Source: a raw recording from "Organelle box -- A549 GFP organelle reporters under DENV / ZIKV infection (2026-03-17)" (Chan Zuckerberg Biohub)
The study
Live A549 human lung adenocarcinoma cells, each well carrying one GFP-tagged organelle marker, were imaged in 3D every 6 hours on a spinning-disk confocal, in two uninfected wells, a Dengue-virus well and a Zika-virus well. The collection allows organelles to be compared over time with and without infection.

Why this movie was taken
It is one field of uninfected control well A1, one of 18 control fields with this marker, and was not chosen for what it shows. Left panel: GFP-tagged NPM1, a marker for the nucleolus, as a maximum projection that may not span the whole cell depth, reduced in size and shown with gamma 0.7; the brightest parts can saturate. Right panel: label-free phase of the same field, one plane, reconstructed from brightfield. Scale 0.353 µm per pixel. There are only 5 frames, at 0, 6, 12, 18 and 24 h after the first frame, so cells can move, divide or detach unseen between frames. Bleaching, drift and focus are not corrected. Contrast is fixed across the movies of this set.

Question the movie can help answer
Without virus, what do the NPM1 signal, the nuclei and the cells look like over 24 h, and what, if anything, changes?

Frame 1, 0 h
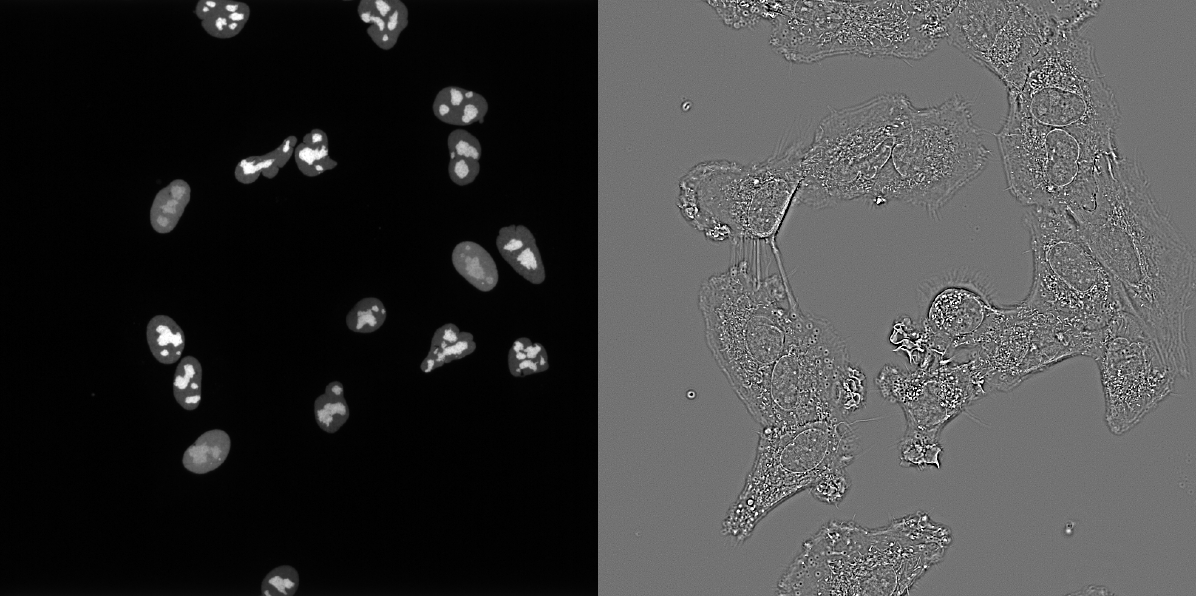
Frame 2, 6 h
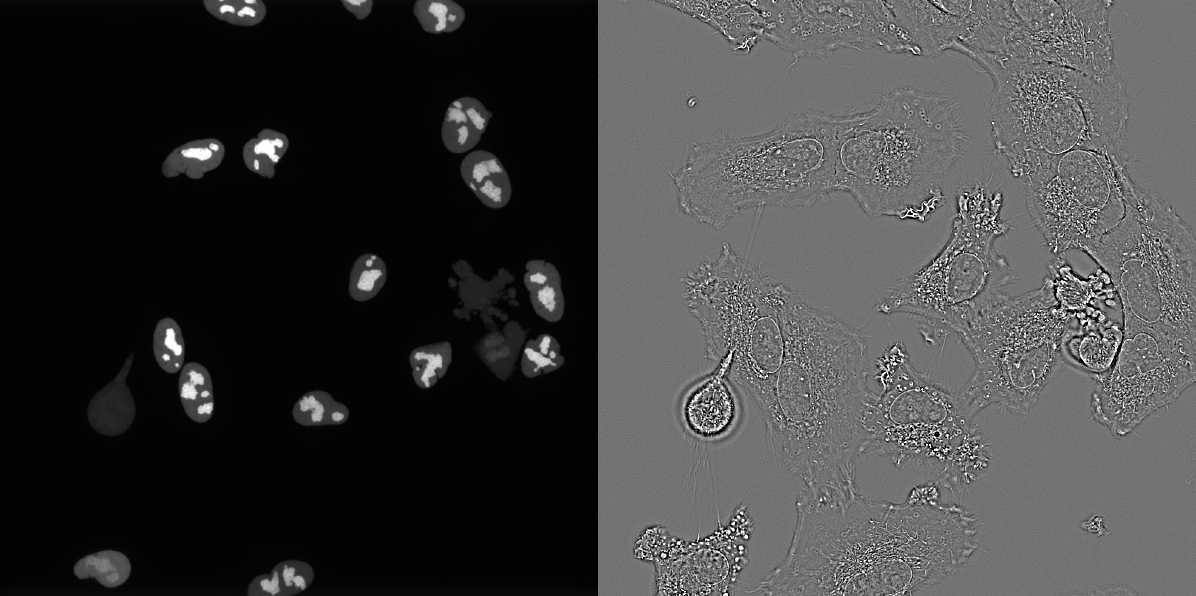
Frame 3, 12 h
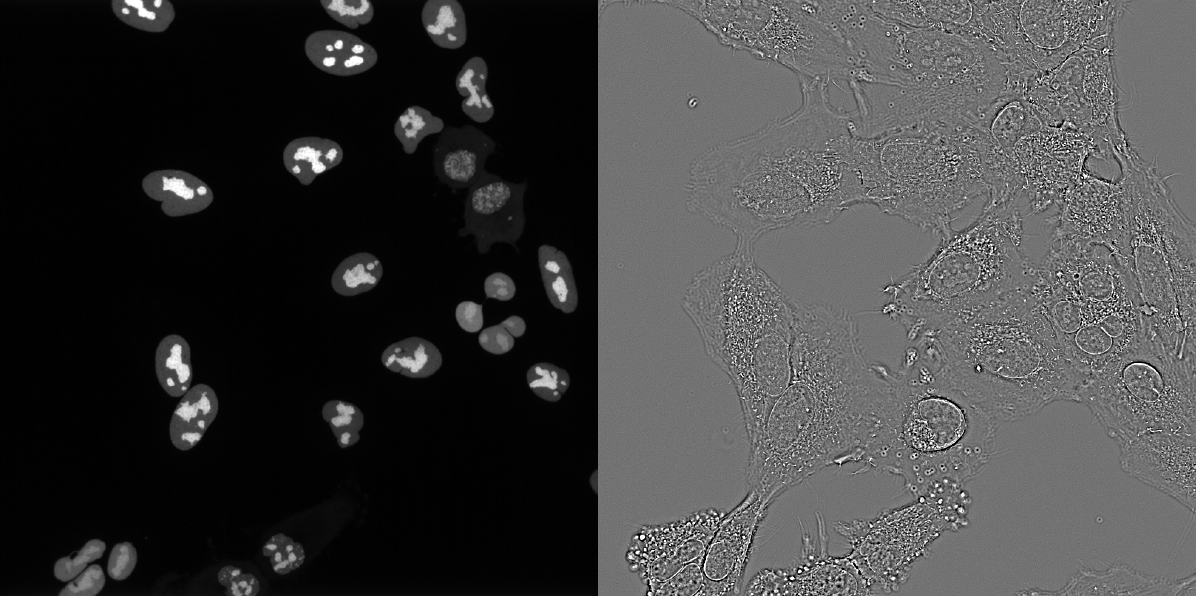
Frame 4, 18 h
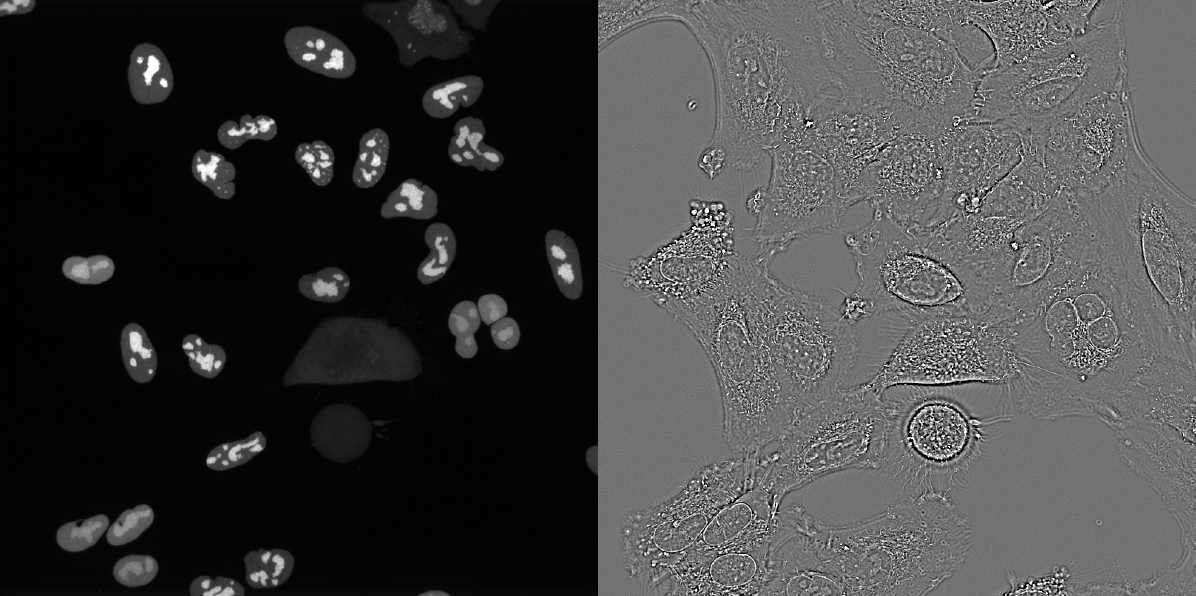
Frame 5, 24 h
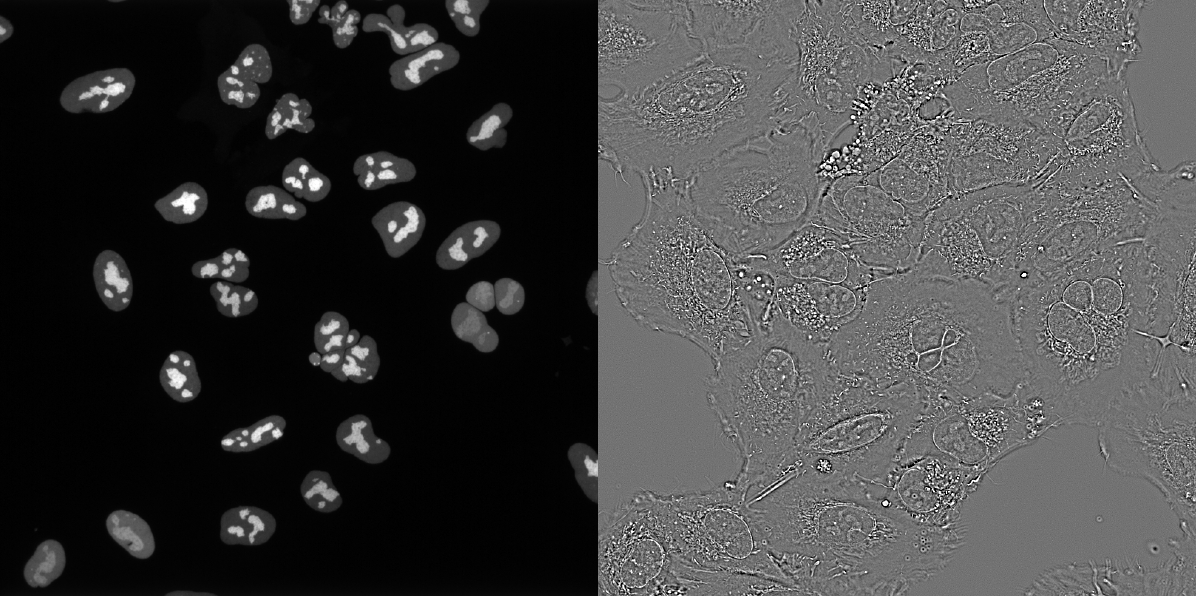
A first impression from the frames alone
Whole-cell NPM1 release without rounding, followed by a multinucleated cell with assembled nucleoli. Seen: at 18 h a flat, spread cell has NPM1 throughout, with no clear nucleus or nucleoli. At 24 h a spread cell there holds a tight cluster of unequal nuclei, most with bright nucleoli. Established: mitotic slippage or failed cytokinesis can produce multinucleation, and mitotic cells normally round up. Inference: this cell either slipped out of mitosis and respread before its nuclear envelopes and import recovered, or entered mitosis while flat. The first would mean adhesion recovers before nuclear import. Only two frames support the link.

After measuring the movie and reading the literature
Spread-out dividing cell, then clustered nuclei nearby
In one cell of a virus-free lung cancer culture, a nucleolar protein had spread through a cell that was angular and attached rather than round, and six hours later a cell in the same place held several unequal nuclei, which would fit a failed division although nobody saw it happen.

No DNA, envelope or import marker exists here and nothing was filmed between 18 and 24 h, so mitosis, its failure and the identity of the cell are inferred. What is seen is one event.

At 18 h an adherent, angular A549 cell of about 870 µm² has NPM1 throughout and no nucleus or nucleolus in GFP or phase; the sphere beside it covers about 330 µm². It is not wholly unrounded, because retraction fibres show that it has drawn in. NPM1 is slightly uneven, with a broad dim zone and a small brighter patch, absent from three round or teardrop cells.

At 24 h, 4.3 µm away, what looks like one cytoplasm holds four or five unequal, apposed nuclear compartments and a micronucleus-like body, most with bright nucleoli. A random point would fall that close to one of the three largest clumps in 0.4% of draws, and within 20 µm in 8.5%, so coincidence is unlikely but not excluded. The cluster has 2.1-2.3 times the area and NPM1 of a typical nucleus. That fits a doubled complement, but it also counts against a simple link: the probable precursor at 12 h was ordinary in size, and two other clumps in the frame are as large.

Across six movies, 6 cells complete in the frame have dispersed NPM1 and no nucleus; 2 are spread, and only 1 of the 5 in uninfected wells. The other spread cell, in the Zika well, has a 15.4 x 2.7 µm dark bar resembling a metaphase plate; afterwards the nearest nuclei are single. This suggests that a cell can be in mitosis while spread, so the shape is not evidence for slippage. It does not show that spread mitosis causes multinucleation: that followed in 1 of 2. The inference that adhesion recovers before nuclear import is untested and unnecessary. Ordinary early G1 pairs are also spread but already have bright speckled nuclei.

The maximum projection can hide chromosomes, as in the round cells, and can make stacked lobes look joined; it would not produce the dim cell without a nucleus, which phase supports separately. A second multilobed cell appears at 12 h near dispersed and telophase-like cells; its lineage was not established.

The record is silent. The nearest work opened shows engineered fibroblasts that stay flat in mitosis with spindle defects and polyploidy (PMC9106588). What is left is one possible spontaneous example in A549, found in no paper in a limited search; I score it low.

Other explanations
The five readings sum to 100%. 1) Mitosis while spread, then failure, 40%: see above. 2) Slippage or late failed exit with respreading before import recovers, 20%. For: broad irregular dark zone, not a plate; bright patch; multinucleated outcome. Against: no earlier full rounding was imaged; retraction fibres equally fit partial retraction. 3) The cluster comes from another cell, from fusion, or from the sphere, 25%. For: 6 h gap; doubled area and NPM1; two other large clumps in the frame. Against: 0.4% chance coincidence at 4.3 µm (8.5% at 20 µm); two similar single nuclei near the sphere's site at 24 h plausibly are its daughters. 4) Interphase rupture, stress or death, 10%. For: NPM1 can leave nucleoli under stress. Against: no nuclear outline in phase, no blebs, and a live spread cell there at 24 h. 5) Normal telophase or early G1, 5%. Against: ordinary ones here show bright speckled nuclei. Projection: a maximum projection that may miss depth could hide chromosomes, and does in the round cells, so absence of a plate is weak evidence; it could also make stacked lobes look joined. It cannot turn a nucleus with nucleoli into this dim uniform cell, and phase separately lacks an outline. Saturation: rejected.

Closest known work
Nearest: PMC9106588 (opened): fibroblasts with kindlin mutations that block its mitotic degradation stay flat in M phase and show spindle defects, prolonged checkpoint signalling and polyploidy. Same: spread mitosis linked to polyploidy. Differs: engineered fibroblasts. Left as new: at most one spontaneous example in A549, seen by NPM1. PMC7423972 (opened): review; confinement that limits rounding causes spindle defects and delay. PMC7614879 (opened): oncogenic Ras speeds respreading after anaphase in MCF10A; not multinucleation or import. PMC8035210 (opened): CENP-E inhibition, slow or rapid exit, multinucleated RPE1; drug-induced. PMC13672370 (opened): slippage gives deformed nuclei, cytokinesis failure binucleate cells. PMC4032110 (opened): NPM1/B23 is a perichromosomal component; GFP-B23 followed through HeLa mitosis. PMC4891019 (opened): chrysotile, cytokinesis regression and multinucleation. PMC10104879 (abstract only): mitotic cells reduce matrix adhesion and do not spread. PMC4562906 (abstract only): Ras senescence, slippage and multinucleation.

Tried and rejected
Saturation, bleaching and drift: 0% saturation in both objects; a multilobed neighbour moved only 4.7 µm; phase cross-correlation gave inconsistent shifts and was not used. Integrated NPM1 between dispersed and nuclear states is unreliable in a maximum projection (sphere 104, flat cell 382), so neither continuity nor doubling is proved by it. Watershed of the cluster merged compartments (4 objects); the count is by eye. The first low-signal census also returned ordinary nuclei and early G1 pairs; a stricter one was run and checked by eye. The patch test also flags a thin 2.7 µm² bright streak in the ZIKV_6 cell, so small bright patches are not specific.

